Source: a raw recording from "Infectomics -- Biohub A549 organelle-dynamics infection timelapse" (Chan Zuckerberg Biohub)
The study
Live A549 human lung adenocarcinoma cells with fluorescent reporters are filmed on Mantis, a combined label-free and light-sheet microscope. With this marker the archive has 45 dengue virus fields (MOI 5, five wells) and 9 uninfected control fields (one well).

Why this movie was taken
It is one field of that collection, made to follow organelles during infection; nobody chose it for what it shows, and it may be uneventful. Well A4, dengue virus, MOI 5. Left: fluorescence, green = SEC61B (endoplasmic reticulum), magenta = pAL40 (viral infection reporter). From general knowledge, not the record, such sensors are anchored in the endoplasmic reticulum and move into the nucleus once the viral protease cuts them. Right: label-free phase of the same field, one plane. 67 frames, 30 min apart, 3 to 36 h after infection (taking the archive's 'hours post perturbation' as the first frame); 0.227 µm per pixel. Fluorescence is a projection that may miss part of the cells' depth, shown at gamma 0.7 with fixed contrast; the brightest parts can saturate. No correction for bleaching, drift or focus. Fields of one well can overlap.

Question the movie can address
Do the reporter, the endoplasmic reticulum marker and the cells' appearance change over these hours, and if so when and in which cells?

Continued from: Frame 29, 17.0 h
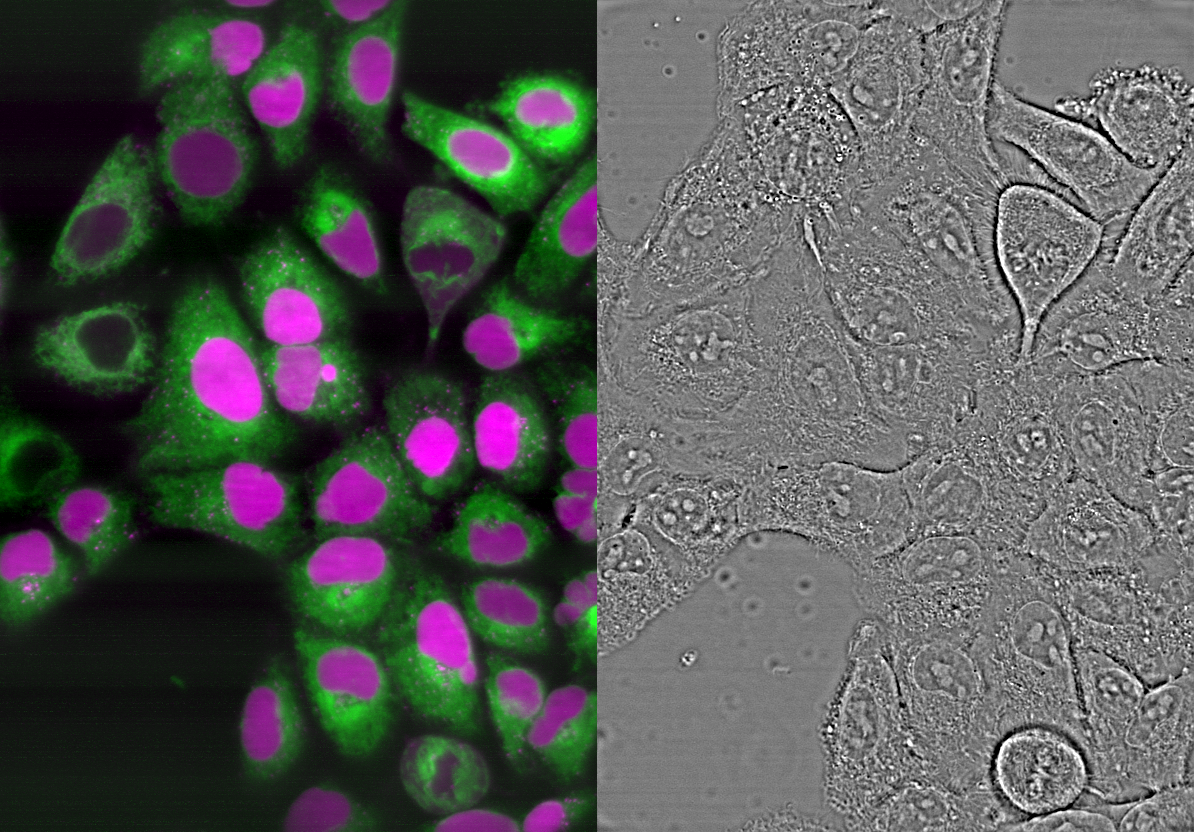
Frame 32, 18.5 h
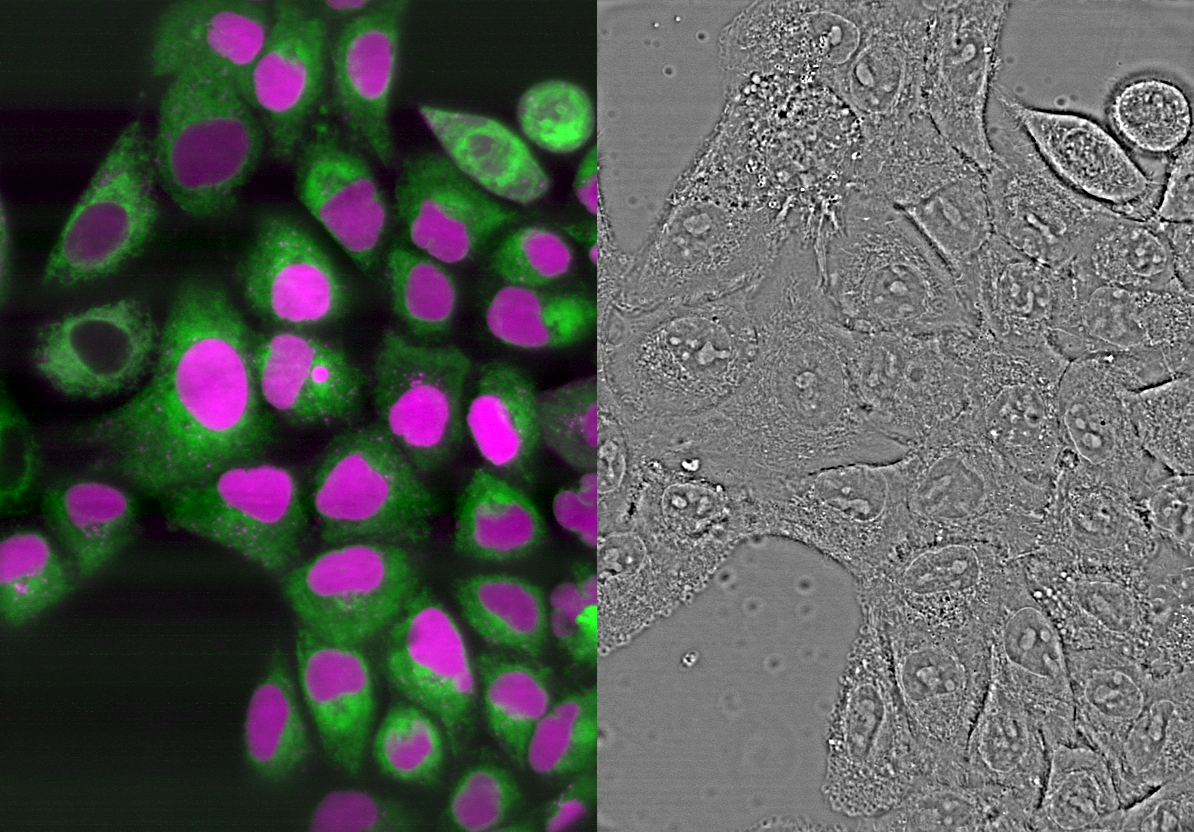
Reporter-positive cells complete division and start new ones, so probable protease activity still has not blocked the cell cycle. The two cells that were in mitosis at 17.0 h have each split by 17.5 h, and a third, at the right margin, rounds at 17.5 h and has divided by 18.0 h. Their daughters respread with reporter back in the nuclei, again fitting re-import of soluble fragment. At 18.5 h both SEC61B-rich cells at the upper right edge lose their nuclear pools in one step, and their ER surrounds irregular central zones: probably mitotic entry, with one a sphere and the other still tapered.

At the left margin, two sisters from one division now part ways. Reporter in the upper one's nucleus has more than doubled since 14.0 h, while the lower one's nucleus stays dark although its cytoplasm carries a similar, modest amount of reporter. It could therefore report cleavage, so it is probably uninfected or well behind.

The dense juxtanuclear ER looks dynamic. It persists beside the once-lobed nucleus and appears in a newly respread daughter, yet spreads out in the topmost lower-cluster cell, while the lower gap cell's brightest-nucleus daughters lack it. Respreading therefore explains some of it, and a viral cause remains unproven.

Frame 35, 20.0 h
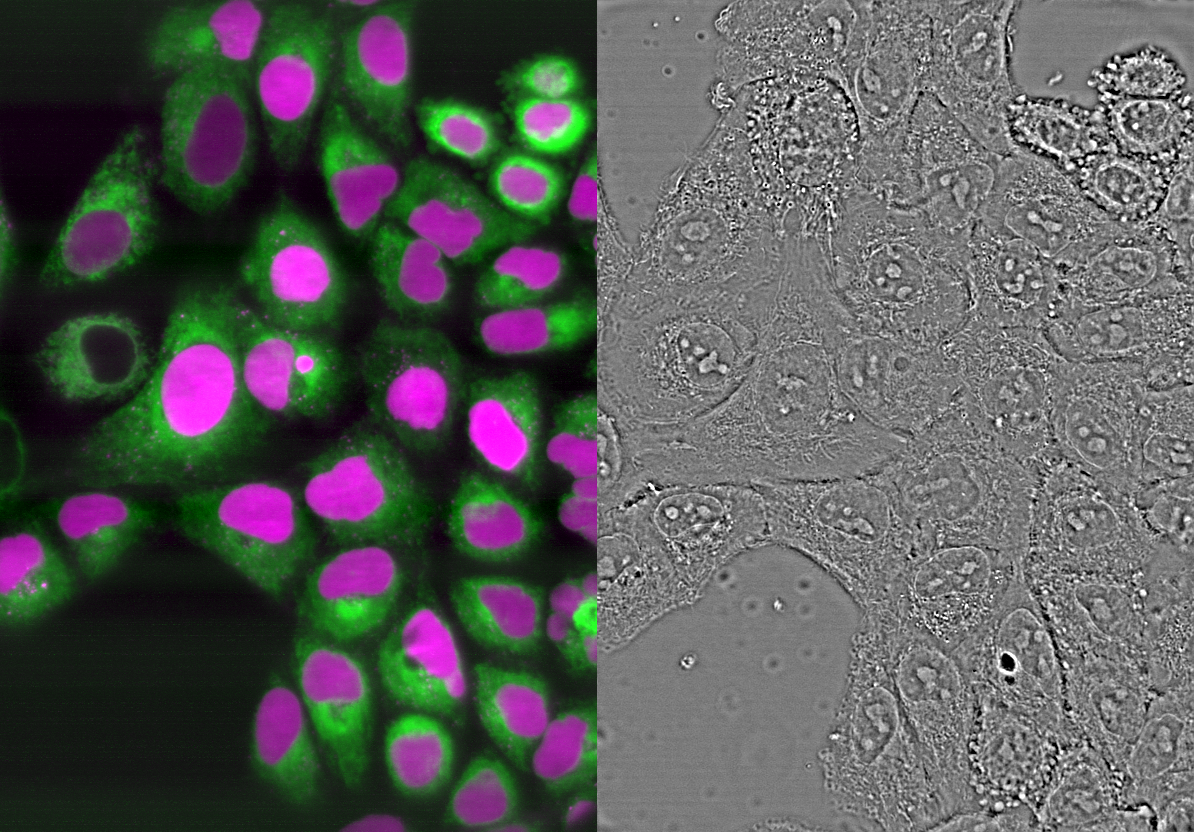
Both SEC61B-rich cells at the upper right edge complete mitosis, so their loss of nuclear reporter was envelope breakdown rather than damage. The sphere has split by 19.0 h, while the tapered cell first rounds and splits by 19.5 h. Reporter is back in the daughters' nuclei at or soon after separation, faster than new cleavage would probably allow and again fitting re-import of an inherited soluble pool. The daughters stay compact with dense SEC61B rims and beaded, probably blebbing, edges, as cells often do before respreading.

In interphase neighbours, dense juxtanuclear ER shapes nuclei: beside the right-margin pair it sits in nuclear concavities, and the lagging sister's nucleus curves around its ER and small body, which swells slightly by 20.0 h. Viral membranes or ordinary centrosomal crowding could both do this.

In a lower-cluster cell whose reporter-filled nucleus was already dented at 18.5 h, a compact body that excludes SEC61B appears beside the nucleus at 19.5 to 20.0 h, perhaps a vacuole or engulfed debris. It can add to the dent but did not start it. The lower left-margin nucleus remains dark, while its sister's keeps filling.

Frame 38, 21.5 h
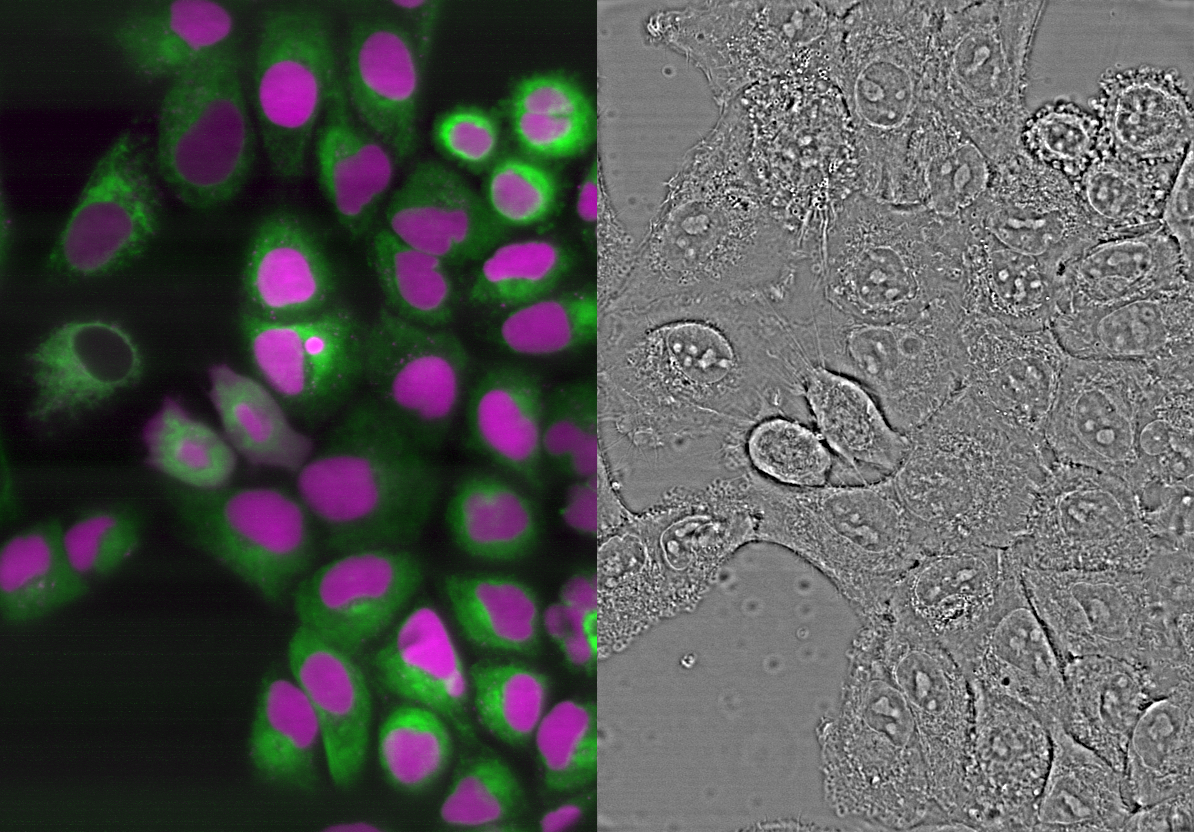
The central couple's brightest-nucleus cell finally divides, so probably some twelve hours of protease activity has not kept it out of mitosis. At 20.5 h it is still spread with a full nuclear pool. By 21.0 h it has contracted, tethered by retraction fibres, and reporter floods its cytoplasm. By 21.5 h there are two daughters, with reporter modestly concentrated in small central nuclei. Reporter also reaches their outer corners, where SEC61B is scarce, supporting a largely soluble pool, no longer held on the ER and only beginning to be re-imported. Both markers dim across the whole field at 21.5 h, so that dimming is not biological.

The dark-nucleus cell at the left margin still shows no cleavage; its ER mesh shifts to one side of the nucleus, as in a crawling cell. At the upper right, two sisters now appear as one body with paired nuclei, either overlapping or fused after failed cytokinesis. The lower-cluster body breaks into small pieces by 20.5 h and has nearly gone by 21.5 h, while the dent in the nucleus stays, so the body did not make it; a short-lived vacuole or debris would fit.

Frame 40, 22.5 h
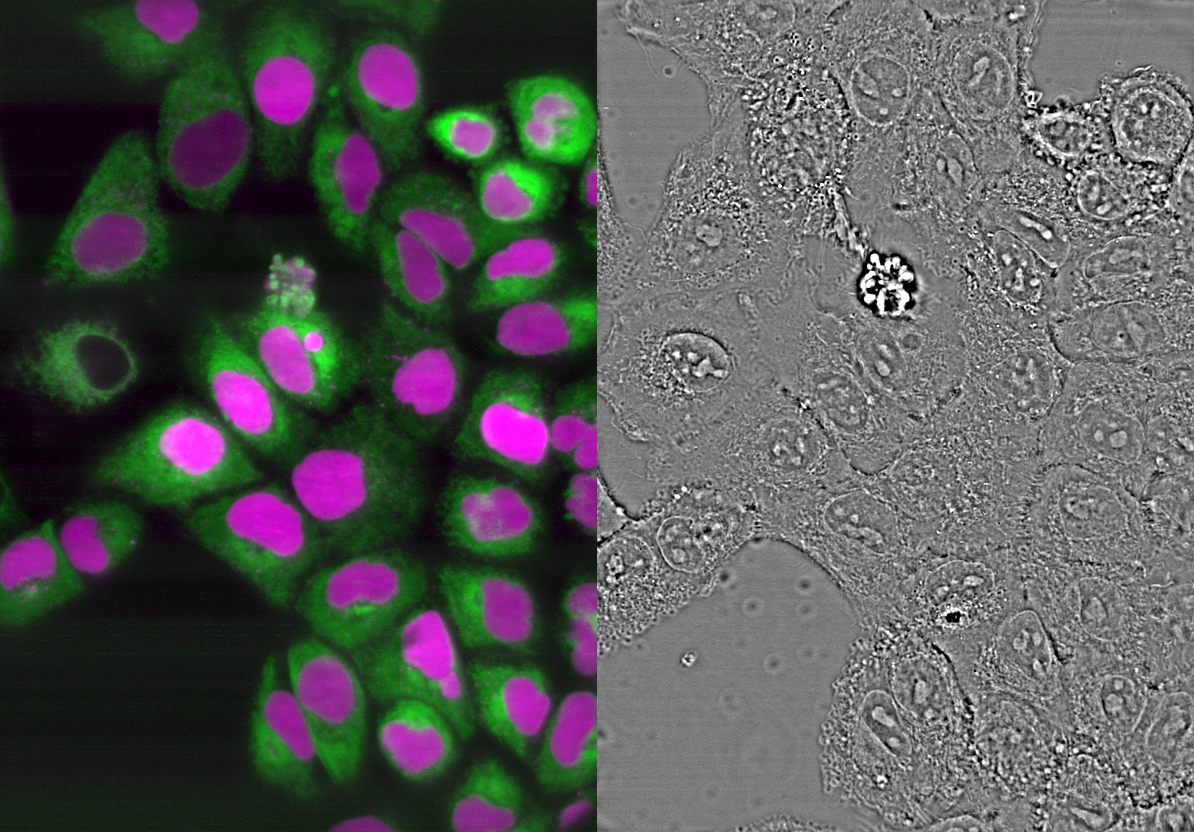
The first clear cell death appears here. The reporter-positive cell just above the lagging sister, probably its sibling, looks spread and intact at 21.5 h, with nucleoli and a full nuclear pool. By 22.0 h it has collapsed into a cluster of blebs. SEC61B sits in separate beads, and the nuclear pool is gone except for a small reporter-rich fragment beside the cluster. At 22.5 h the remnant is more compact and does not divide, so this is probably apoptosis. Infection could be the trigger, but one death cannot show that. Its neighbour with the small body stays intact, so strong cleavage does not set one common time of death.

Meanwhile, both daughters of the central couple's brightest-nucleus cell respread by 22.0 h. Reporter leaves their cytoplasm and fills the enlarged nuclei, completing the expected re-import of soluble fragment. The left-margin cell's nucleus remains dark, and the paired-nuclei body at the upper right persists without resolving overlap from fusion.

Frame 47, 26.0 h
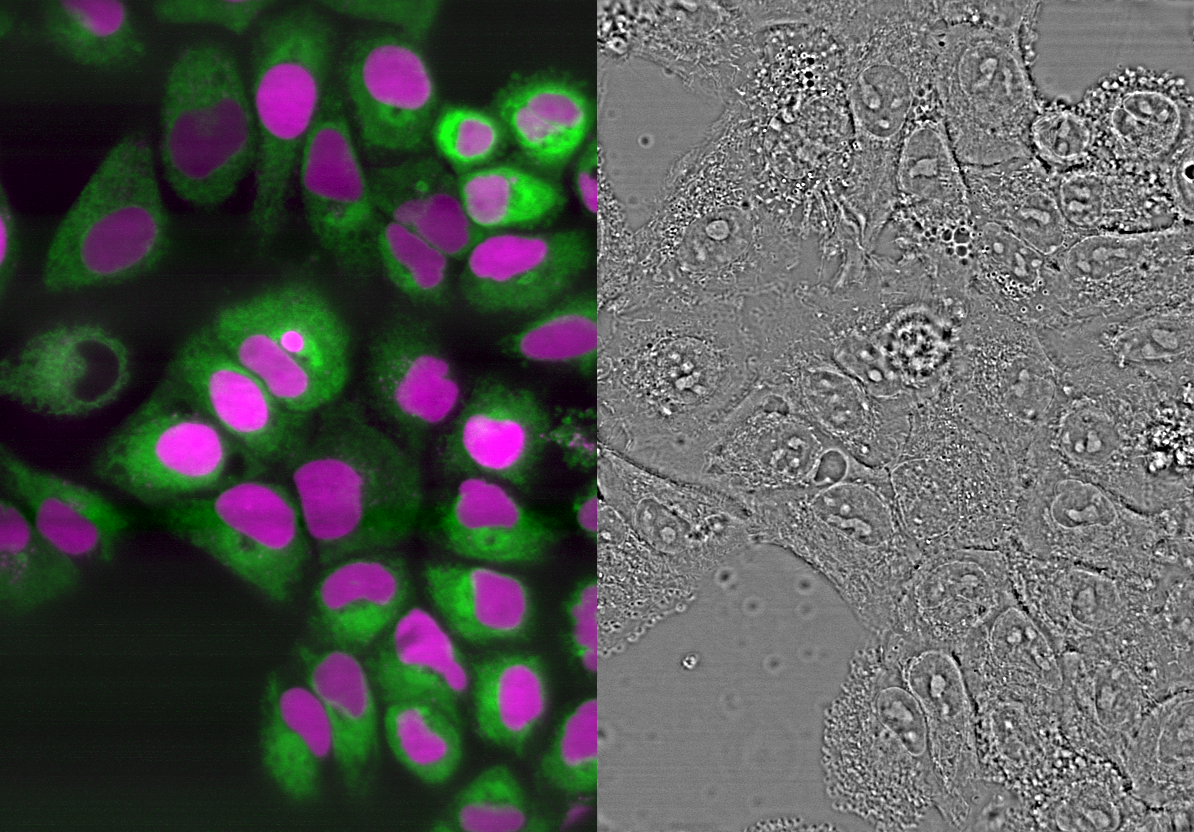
Cell death now spreads beyond the first cell, while no new mitosis is evident. At the right margin, the lobed, reporter-filled nucleus beside a very bright neighbour still looks intact at 24.5 h. By 25.0 h that cell is a blebbed cluster of SEC61B beads and small reporter fragments, probably apoptotic. The bright neighbour survives, again separating cleavage strength from time of death. At the island's upper left corner, another spread cell collapses into blebs and SEC61B beads by 25.5 h; its nucleus is out of view, so its reporter state is unknown. The first corpse loses almost all fluorescence by 24.0 h but remains visible in phase over the cell with the small body. Leakage or protein breakdown would explain this; engulfment by that cell is possible but unproven.

Vacuoles appear in living, reporter-positive cells. In the upper island they form from 23.5 to 24.0 h, ring one nucleus by 24.5 h, then gather toward one end by 26.0 h; SEC61B outlines gaps among them, so they are probably endosomal or lysosomal, although dilated ER remains possible. Larger ones border a daughter of the central couple's brightest-nucleus cell at 25.0 to 26.0 h.

The lower-left cell contracts, then respreads without dividing. The left-margin nucleus stays dark.

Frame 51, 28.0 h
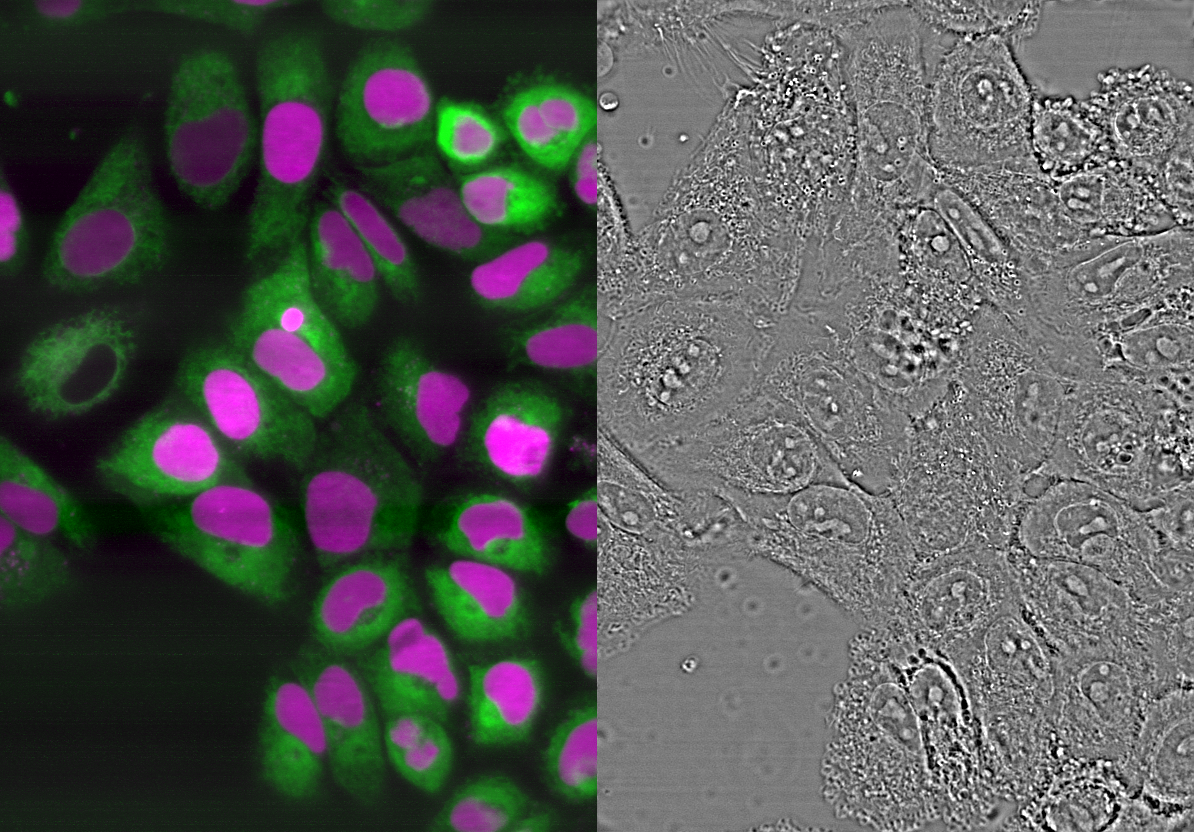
The island spends these two hours rearranging: no cell divides or newly dies, and nuclear reporter persists, although its cleaved pool no longer says much about ongoing protease activity. In the upper island, one cell's nucleus slides away from its paler neighbour and is squeezed into a narrow ellipse against the formerly vacuolated cell. That cell survives, its vacuoles largely gone by about 27.5 h, which favours transient endosomal or lysosomal swelling over a death programme.

Dense ER increasingly shapes nuclei. SEC61B fills a deepening notch in that cell, in a lower-cluster cell whose nucleus becomes lobed, and in the very bright right-margin cell, whose nucleus stays intact but uneven. Viral membranes could do this, as could centrosomal crowding in compacted cells.

The upper-right cells remain compact and beaded-edged, so their shape no longer fits a brief pause before respreading; infection stress is possible, and a cell at the bottom edge of the lower cluster draws in with a similar beaded margin by 28.0 h. Another lower-cluster cell begins to form vacuoles around its intact nucleus by 27.5 h. The left-margin nucleus still excludes reporter.

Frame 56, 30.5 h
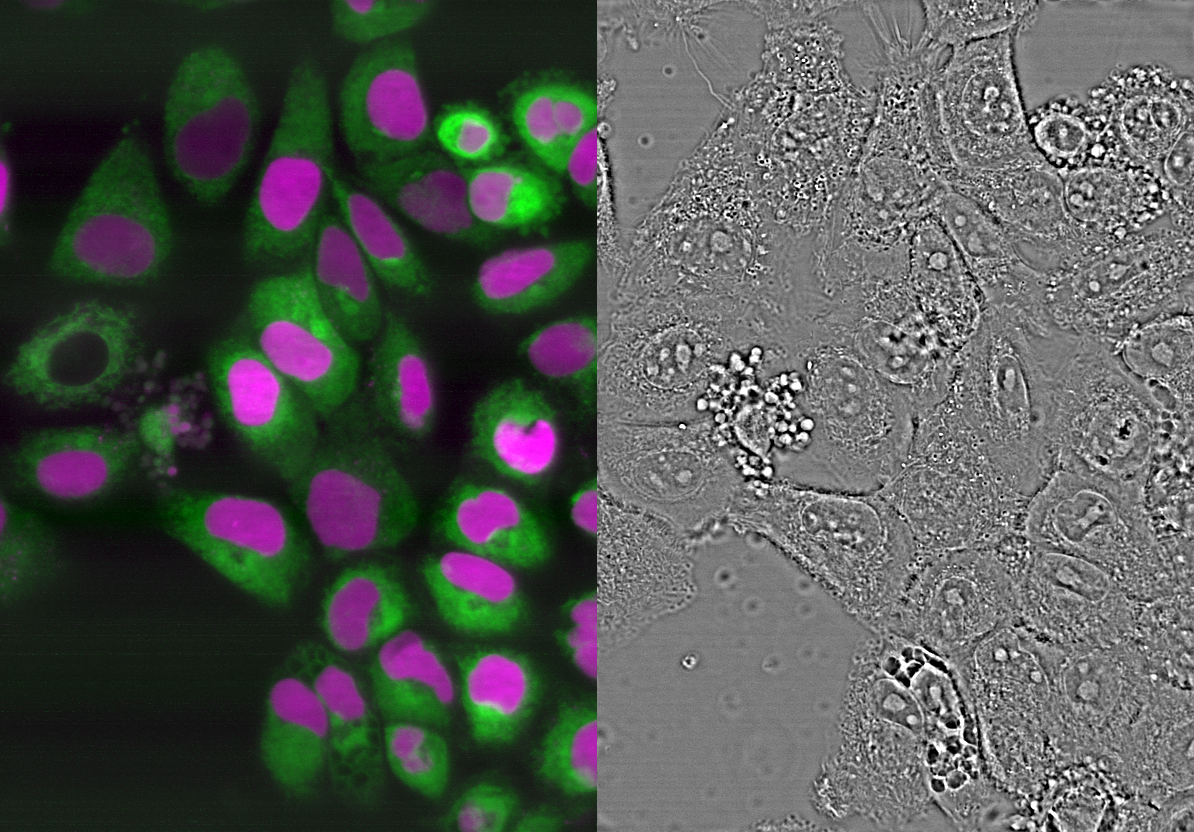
A third cell with cleaved reporter dies, while a structure apparently ruptures or fuses in a nearby cell. The dying cell, probably a daughter of the central couple's brightest-nucleus cell, is spread with a full nuclear pool at 28.5 h, some two and a half hours after vacuoles beside it cleared. By 29.0 h it is a cluster of blebs holding small reporter fragments and SEC61B beads, again probably apoptosis. The cluster stays compact until 30.0 h, then scatters by 30.5 h as the corpse disintegrates. Its apparent sibling survives with an equally bright nucleus.

The lagging sister's small body vanishes between 28.5 and 29.0 h and its main nucleus brightens by about a quarter in the same step. A micronucleus releasing reporter for re-import would fit, as would fusion with the nucleus.

The vacuoles in the lower-cluster cell enlarge from 28.5 h, outlined by SEC61B, its nucleus still whole; swollen endolysosomes or dilated ER could both do this. The very bright right-margin nucleus is notched at 30.5 h around small vacuoles that exclude SEC61B. No cell divides, and the left-margin nucleus still excludes reporter.

